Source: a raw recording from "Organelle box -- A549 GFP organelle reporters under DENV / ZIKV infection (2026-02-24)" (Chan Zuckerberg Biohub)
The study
Live A549 human lung adenocarcinoma cells, each well carrying one GFP-tagged organelle marker, are imaged in 3D every 6 h on a spinning-disk confocal, either uninfected (two replicate wells) or infected with dengue or Zika virus. The collection lets organelles and cell appearance be compared across these conditions.

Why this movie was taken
It is one field of an uninfected control well (B6), one of 17 uninfected fields with this marker; dengue (C6) and Zika (D6) have nine each. Left panel: GFP-tagged PEX3, a peroxisome marker, as a maximum projection that may not span the whole cell depth, gamma 0.7, brightest parts may saturate. Right panel: label-free phase of the same field, one plane, reconstructed from brightfield. No channel reports infection; machine-predicted nucleus and membrane channels are not shown. There are only 4 frames, at 0, 6, 12 and 18 h after the first; filming of the experiment began a few hours after virus was added to the infected wells. Scale 0.352 µm per pixel. Cells can move, divide or detach unseen between frames. Bleaching, drift and focus are not corrected. The field was not chosen for what it shows and may be uneventful.

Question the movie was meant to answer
Without virus, do the number, brightness and distribution of PEX3-labelled structures, and the number, shape and arrangement of the cells, change over 18 h, and if so how?

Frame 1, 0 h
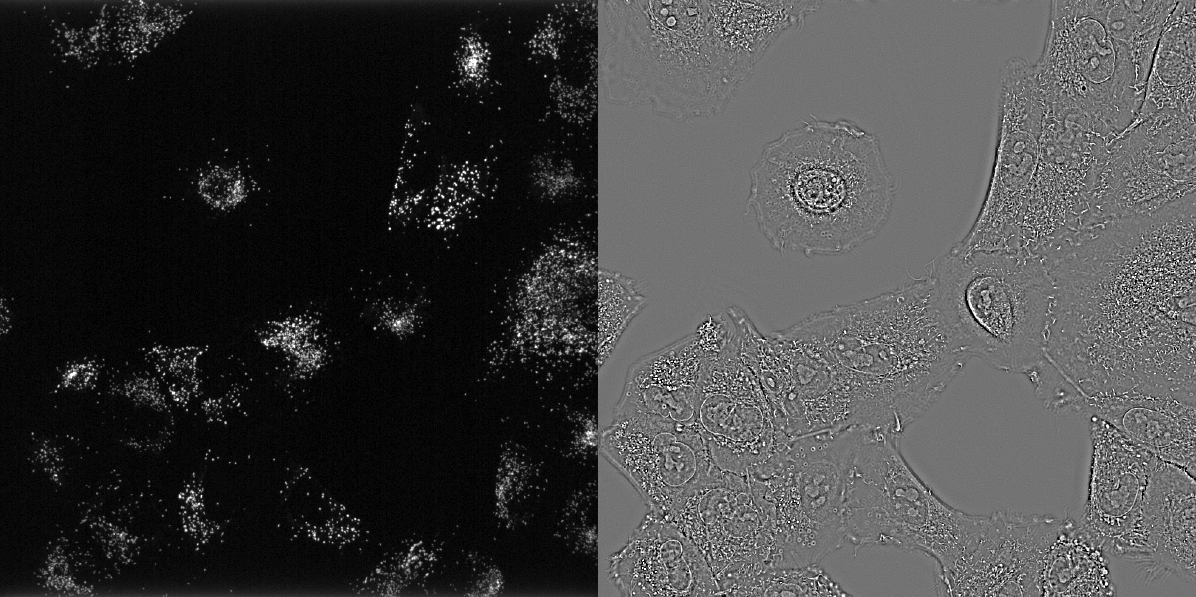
These A549 cells are lung adenocarcinoma cells that grow as a loose epithelial sheet, and GFP-PEX3 marks their peroxisomes. PEX3 sits in the peroxisomal membrane and docks PEX19, which delivers newly made membrane proteins, so it is needed to build and maintain the organelle. Peroxisomes oxidise very-long-chain fatty acids, break down hydrogen peroxide and carry the antiviral adaptor MAVS. In other work, dengue and Zika capsid bound PEX19 and capsid expression cost A549 cells peroxisomes, though for Zika capsid the loss did not need the PEX19 contact [PMC8874546]; this well shows how the population behaves without virus.

The culture is subconfluent, with about a third of the field bare: cells press together in patches around gaps, some with taut, concave free edges, while one isolated cell has spread about 50 µm across as a round disc with a thin ruffled rim. Its peroxisomes gather around the nucleus and leave the lamella sparse, probably held there by microtubule motors and by the thicker cytoplasm. Most cells contain scattered puncta, as expected for separate organelles.

Neighbours differ widely. One very large cell holds a great many dimmer puncta, whereas cells at the edge of the upper patch carry fewer, about half again as bright; puncta of both kinds are too near the resolution limit to say that their size differs. Unequal tag expression, unequal division of the organelles, or cell thickness could each explain this. No cell is clearly in mitosis.

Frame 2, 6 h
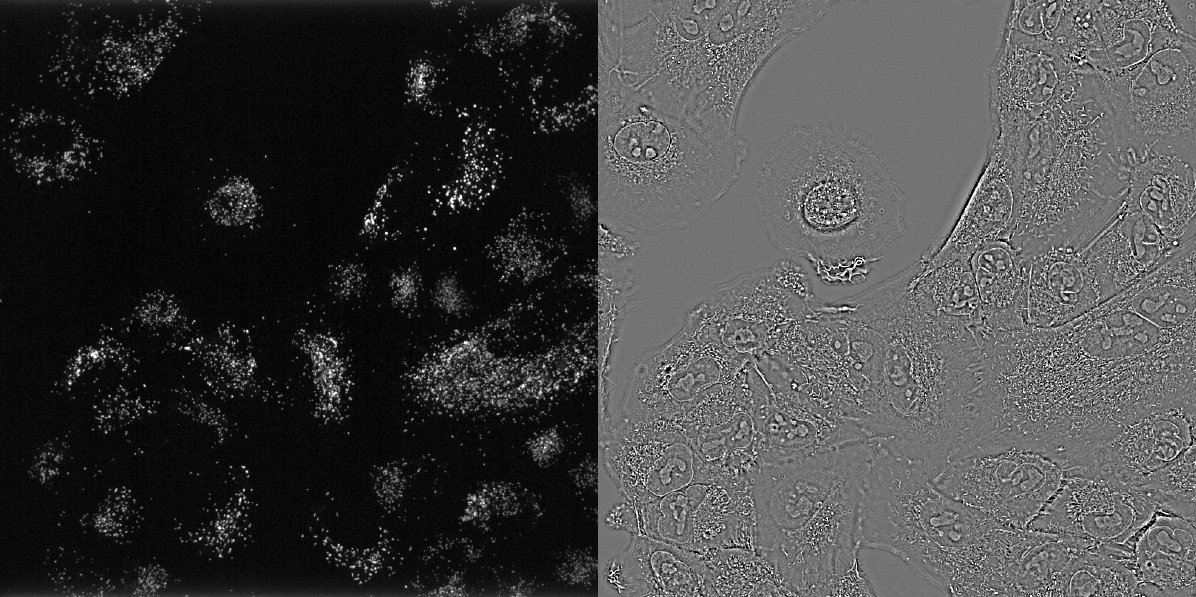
The epithelial cells have moved into free space, halving the bare area to about 18% of the field. The large lower gap is filled by thin cell margins that now touch across it, with only a small opening left at the field's bottom edge, and well-spread cells have advanced into the upper gap from the side. Crawling and spreading probably closed the gap, but nuclei in view have also risen, from about 27 to the mid-thirties, so added cells contributed. Several small nuclei lie near the taut margin, including close neighbours with similarly fine, dim PEX3 puncta; they could be daughters of an unseen division or incoming cells.

The very large cell appears to have extended toward the former gap, and its nuclear region, now fully in view, holds two nuclei pressed side by side. Its numerous peroxisomes form a broad band beside them, consistent with the organelles being carried along as the cytoplasm reshapes. Two smaller neighbours in the centre each keep their peroxisomes on the outer side of their own nucleus, the right-hand one as a dense band. Cells along the taut margin still carry fewer, brighter puncta after changing shape, which favours a lasting difference, such as tag level, over cell thickness alone.

The isolated cell remains spread, with its peroxisomes still perinuclear. Peroxisomes remain punctate throughout, with no obvious population-wide loss.

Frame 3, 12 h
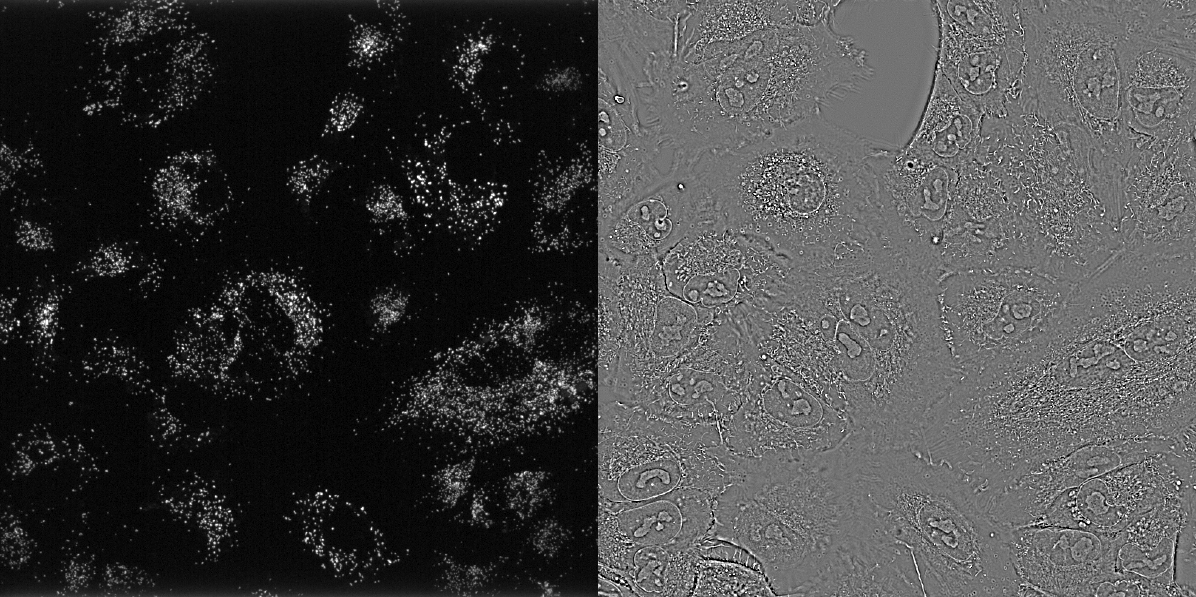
The sheet has nearly sealed the large gap, leaving one small opening of about 1,300 µm² at the top. On one side of it a spread cell puts out a fringed, ruffled edge, while the facing margin stays smooth and concave. Crawling lamellae have probably done most of the closing, with the smooth edge under contractile tension; in other epithelia cables act at concave edges and lamellipodia at convex ones [PMC12527913].

The formerly isolated cell, recognisable by place and coarse granules, now lies within the sheet. Its peroxisomes remain near the nucleus but have spread into a looser, one-sided cloud, perhaps following cytoplasm or microtubules as contacts formed.

The very large cell's peroxisomes now wrap around its two abutting nuclei. If both are its own, polyploidy could help explain its many organelles. In the centre, peroxisomes seem to ring one large nuclear region, but two nuclei overlap inside it: the arc on one side is probably the earlier band, curved around its own nucleus, and the cloud on the other belongs to the neighbour. Two cells pressing together is likelier than one cell redistributing its organelles.

A cell in the upper patch still carries sparse, bright puncta although they have rearranged, supporting a lasting cell-specific difference. Peroxisomes remain abundant and punctate, and no cell is clearly in mitosis.

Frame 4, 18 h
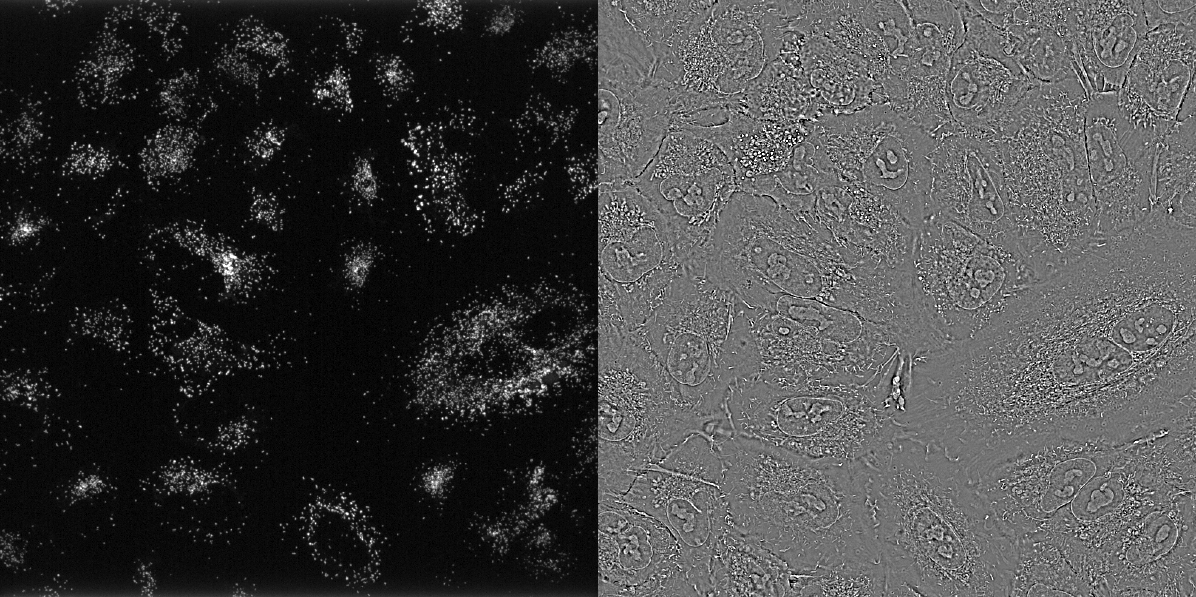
The cells have closed the last gap, and the sheet now looks continuous across the field. Cells from both sides probably crawled in, with incoming neighbours or unseen divisions adding to the smaller nuclei now packed where it was.

The very large cell still holds two nuclei side by side inside one peroxisome-filled cytoplasm. The thin line between them ends where the nuclei end, as touching nuclear envelopes would, and no border crosses the cytoplasm around them, strengthening the case that it is binucleate. Its organelle-poor margin remains broad and thin.

The two central nuclei that overlapped earlier have drawn apart, and a border now runs between them, so they belonged to neighbours. The upper cell gathers its peroxisomes into a dense cluster at one end of its nucleus, and the lower keeps a looser cloud. Microtubule transport toward the centrosome could gather them, as could local thickening. Above, a compact, peroxisome-rich patch overlies coarse granules, possibly the formerly isolated cell pulled in and crowded, though a second granular cell lies close by and six hours makes its identity uncertain.

The cell with fewer, brighter puncta persists. Over 18 h, nuclei in view rose from about 27 to 38 while bare ground went from a third of the field to none, so the mean area per nucleus stayed roughly 1,100 µm²: added cells, not flatter ones, account for much of the cover. Peroxisomes are repositioned and stay punctate, with no obvious population-wide loss.

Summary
A549 cells advance until contact with neighbours limits their free edges, while GFP-PEX3 marks the peroxisomes they carry and reposition. At 0 h the cells formed patches around bare gaps, which took up about a third of the field, with one round, isolated cell about 50 µm across. By 6 h the large lower gap was filled and about 18% was bare. By 12 h the isolated cell lay within the sheet and one opening remained, between a ruffled edge and a smooth, concave margin. By 18 h the sheet looked continuous. Nuclei in view rose from about 27 to 38, so area per nucleus hardly changed: crawling probably carried the edges forward, but cells added by unseen division or entry account for much of the cover.

Peroxisomes stayed punctate and mostly around or beside nuclei, leaving thin margins sparse. Their arrangement changed as cells reshaped: a very large cell's peroxisomes formed a band at 6 h, then surrounded its two nuclei at 12 and 18 h. An apparent peroxisome ring in the centre at 12 h came from two neighbours whose nuclei overlapped; they were separate at 6 h and had a border between them at 18 h. Motor-driven transport and cytoplasmic flow are both plausible causes. PEX3's role in peroxisome upkeep is known from other work and was not tested here.

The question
Partly answered. Cell arrangement clearly changed: gaps closed, nuclei became more numerous overall (mostly between 0 and 6 h), and free lamellae and taut edges gave way to contacts. Peroxisome distribution changed within cells, shown best by the very large cell (0 to 18 h). Detected puncta rose from about 1,800 to 2,900, nearly in step with covered area (62 to 65 per 1,000 µm²), and their typical brightness held steady while the brightest tenth dimmed by about a tenth. In three other uninfected fields density rose by a fifth to a third, so a steady density is not a rule. Number or brightness per cell cannot be judged without segmentation, given projection, saturation and uncorrected focus and bleaching. No general peroxisome loss or clumping is apparent. One uninfected field cannot establish an infection difference.

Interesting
1. The very large cell appears to hold two nuclei in one peroxisome-rich cytoplasm (6, 12 and 18 h). Failed cytokinesis or fusion could produce this, and peroxisome number might scale with cell volume or ploidy. Binucleation is fairly likely, because the nuclei stay paired while the central pair of neighbours separated; scaling is speculative. Membrane and DNA staining, with peroxisome counts per volume, would test both.

2. At least one upper-patch cell apparently keeps fewer, brighter puncta from 0 to 18 h, about 1.4 to 1.9 times as bright as the very large cell's but no wider at this resolution. Persistence is fairly convincing, though identity across gaps is inferred. Higher tag expression or reduced peroxisome division could explain it. Frequent tracking, super-resolved PMP70 or catalase staining for size, and DRP1 or PEX11β perturbation would help.

3. The shrinking upper gap had a smooth, concave margin facing a ruffled one (12 h). Contractile cable tension and lamellipodial crawling may share closure, as in other epithelia [PMC4510701]. The shapes are clear, the mechanism is a guess. Live actin and myosin imaging, with Rac/Arp2/3 or myosin inhibition, would separate them.

